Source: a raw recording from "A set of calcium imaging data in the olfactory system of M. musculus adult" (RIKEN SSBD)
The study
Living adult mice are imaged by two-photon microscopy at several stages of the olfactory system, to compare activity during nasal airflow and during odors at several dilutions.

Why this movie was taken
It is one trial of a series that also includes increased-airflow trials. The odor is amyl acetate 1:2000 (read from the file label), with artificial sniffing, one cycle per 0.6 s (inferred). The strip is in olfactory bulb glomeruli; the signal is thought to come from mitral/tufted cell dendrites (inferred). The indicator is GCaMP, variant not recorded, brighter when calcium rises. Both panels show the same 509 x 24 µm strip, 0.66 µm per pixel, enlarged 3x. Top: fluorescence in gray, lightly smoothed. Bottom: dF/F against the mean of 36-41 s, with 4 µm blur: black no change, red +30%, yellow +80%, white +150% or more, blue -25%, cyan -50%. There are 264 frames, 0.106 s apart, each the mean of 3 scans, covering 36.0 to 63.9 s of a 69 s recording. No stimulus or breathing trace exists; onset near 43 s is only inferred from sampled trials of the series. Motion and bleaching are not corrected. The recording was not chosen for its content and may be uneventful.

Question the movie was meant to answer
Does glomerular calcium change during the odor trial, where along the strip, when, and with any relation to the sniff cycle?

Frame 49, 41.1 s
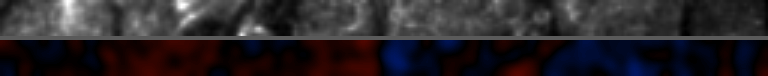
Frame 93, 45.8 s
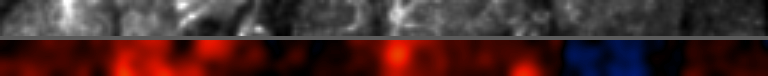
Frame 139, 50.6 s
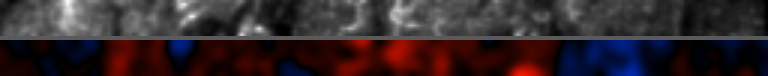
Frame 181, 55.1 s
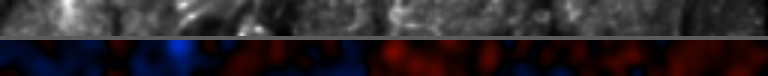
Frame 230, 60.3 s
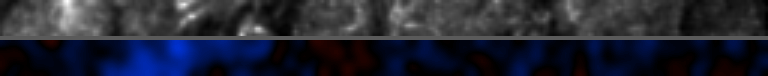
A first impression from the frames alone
Unexcited glomerulus falls and loses half its sniff swing, then returns within about 0.3 s when excitation ends. This compartment is low at most sampled moments from 44.0 to 54.2 s, with a fairly sharp edge toward the excited neuropil. The notes measured about 5% low and a halved sniff swing. It returns to baseline by 54.9 s as the other glomeruli let go, and its swing recovers. The opposite sign and fast release argue against bleaching or shared movement. The notes report that it is among the strongest responders to increased airflow. Odor may therefore subtract the airflow drive in a mechanically responsive channel, through lateral or presynaptic inhibition, receptor antagonism in the nose, or a change in airflow when the odor valve opens.

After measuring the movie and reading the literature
Airflow-driven glomerulus stays dim and flatter during odor
In one recording, most of one mouse olfactory bulb patch that brightens strongly with increased airflow was slightly dim and pulsed less while an odor excited its neighbours, then brightened near odor end; but the dimming had started before the odor, so the cause is unproven.

What is missing comes first. The claim that odor lowers this glomerulus needs an odor repeat, a blank-valve trial and a flow trace; none exists. The one test this movie allows at onset came out against it: compared with the last pre-odor seconds, the odor period is not significantly lower (p=0.53 for the compartment, 0.06 for its core), and all 4 of 4 late pre-odor cycles were already below the early median in level and in swing. The same sag precedes the stimulus in the airflow movie, so it occurs in 2 of 2 movies.

What is seen, in 1 compartment of 1 odor trial, is this. While tissue to its left is excited, the compartment sits 6-8% below reference and its core 10-11%. In 15 of 15 odor cycles its mean is below the pre-odor median, against 0 of 15 in region C; in 12 of 15 it is below the post-odor median. The sniff component goes from 6.2 to 3.5 and back to 6.1%, most clearly at 45-48 s and only partly later. Peaks fall more than troughs. Near the inferred odor end, level and swing rise together at 54.8 s: an 11.1% step, where the largest step elsewhere in the compartment is 7.2%. Neighbours release between 54.9 and 56.3 s. Its right third does not follow: only 4 of 15 cycles are below the post-odor median, and its offset step is no larger than its ordinary fluctuations. In the airflow movie the whole compartment is the strongest responder, +115%.

Processing did not create this: nothing is clipped, undoing the gamma does not matter, and movement is negligible. But the 36-41 s reference begins while the compartment is high and exaggerates the fall, the excerpt starts too late to show where the sag came from, and scattered light may mask both an onset fall and suppression on the right.

I put a true odor effect at 0.65, drift alone at about 0.25. Cause is untested. Another airflow-responsive region keeps its swing, which argues against a general flow drop without excluding a small one; receptor, presynaptic and lateral inhibition all fit.

Such suppression is known. The nearest paper I opened, PMC8059884, shows odor suppression of mitral/tufted calcium with matching loss of glutamate input; PMC6597857 and PMC11908152 also report suppression, and PMC13116878 proposes airflow-driven basal activity as the level odors reduce. What remains is one example pairing suppression with strong airflow drive. The probable source paper was not readable and may already plot it.

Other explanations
1) Slow drift of G alone. For: sag before the stimulus in 2 of 2 movies and again at 58-64 s. Against: the offset step exceeds all others in G and G2; swing stays near 6% during the late sag. About 0.25 as the whole cause; very likely a contributor.
2) Lower airflow while the odor valve is open. For: G is the most flow-sensitive region; no flow trace. Against: C, airflow-driven (+72%), keeps its swing, though C is also odor-excited, so a small flow drop is not excluded. About 0.1 (it would count as an odor-trial effect, but not an odor effect).
3) Receptor, presynaptic or lateral inhibition: not separable. G releases at 54.8 s, neighbours 54.9-56.3 s; within one sniff of the nearest, so order does not decide.
4) Movement, focus, bleaching: within-compartment correlation 0.98-0.99, reversible. About 0.02.
5) Blood-flow absorption: expected slower and to scale swing only in proportion (established knowledge, inference). About 0.03; not tested.
6) Reference window 36-41 s starts while G is high and exaggerates the fall: a real contributor.

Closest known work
NEAREST: PMC8059884 (opened, passages). Same: odor suppression of mitral/tufted calcium in glomeruli, nearly always with suppressed glutamate input. Different: the passages I read do not test whether suppressed glomeruli are airflow-driven. Left as new: only the pairing, in 1 compartment, of odor suppression with a strong airflow response.
PMC6597857 (opened, passages): artificial inhalation with GCaMP; suppression in 8 of 93 mitral and 5 of 240 superficial tufted cell-odor pairs; detection depends on fluctuating baseline activity, as here. No increased-airflow test in what I read.
PMC11908152 (opened, passages): awake two-photon mitral/tufted glomeruli; stronger excitation drives higher suppression in subsets.
PMC7335155 (opened, passages): odor antagonism in sensory axons and cell bodies; cites Inagaki, Iwata, Iwamoto and Imai 2020 on inhibition in sensory neurons in vivo, which I did not open.
PMC13116878 (opened, passages): basal, partly airflow-driven glomerular activity enables odor-evoked decreases; nearest in concept.
PMC3610170 (opened, passages): mitral/tufted imaging, anesthetized and awake; nothing on this pairing in the passages.
PMC8691435 (not opened, abstract): honey bee air and odor superposition.

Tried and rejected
Not runnable: odor repeat, blank valve, flow trace, paired axon imaging. Came out against: fall at odor onset, and difference from the last pre-odor seconds; even fall across the compartment. Movement: too small. Optical gain loss of 5-10%: cannot give a 45% swing loss (inference). General loss of sniffing: rejected in simple form (C keeps, E gains swing).
Processing check: no clipped or zero pixels in G; without gamma correction the pattern holds (odor -5.5%, pre-odor sag -3.9%, after +0.9%; swing 5.0, 2.9, 4.9%). Single optical plane and narrow strip: light from other depths and an excited border strip can mask suppression on the right. Averaging 3 scans to 0.106 s lowers swing alike in all periods. Only 36-63.9 s is kept, so the origin of the pre-odor sag is not visible. Positive control: the same measures find the +115% airflow response.

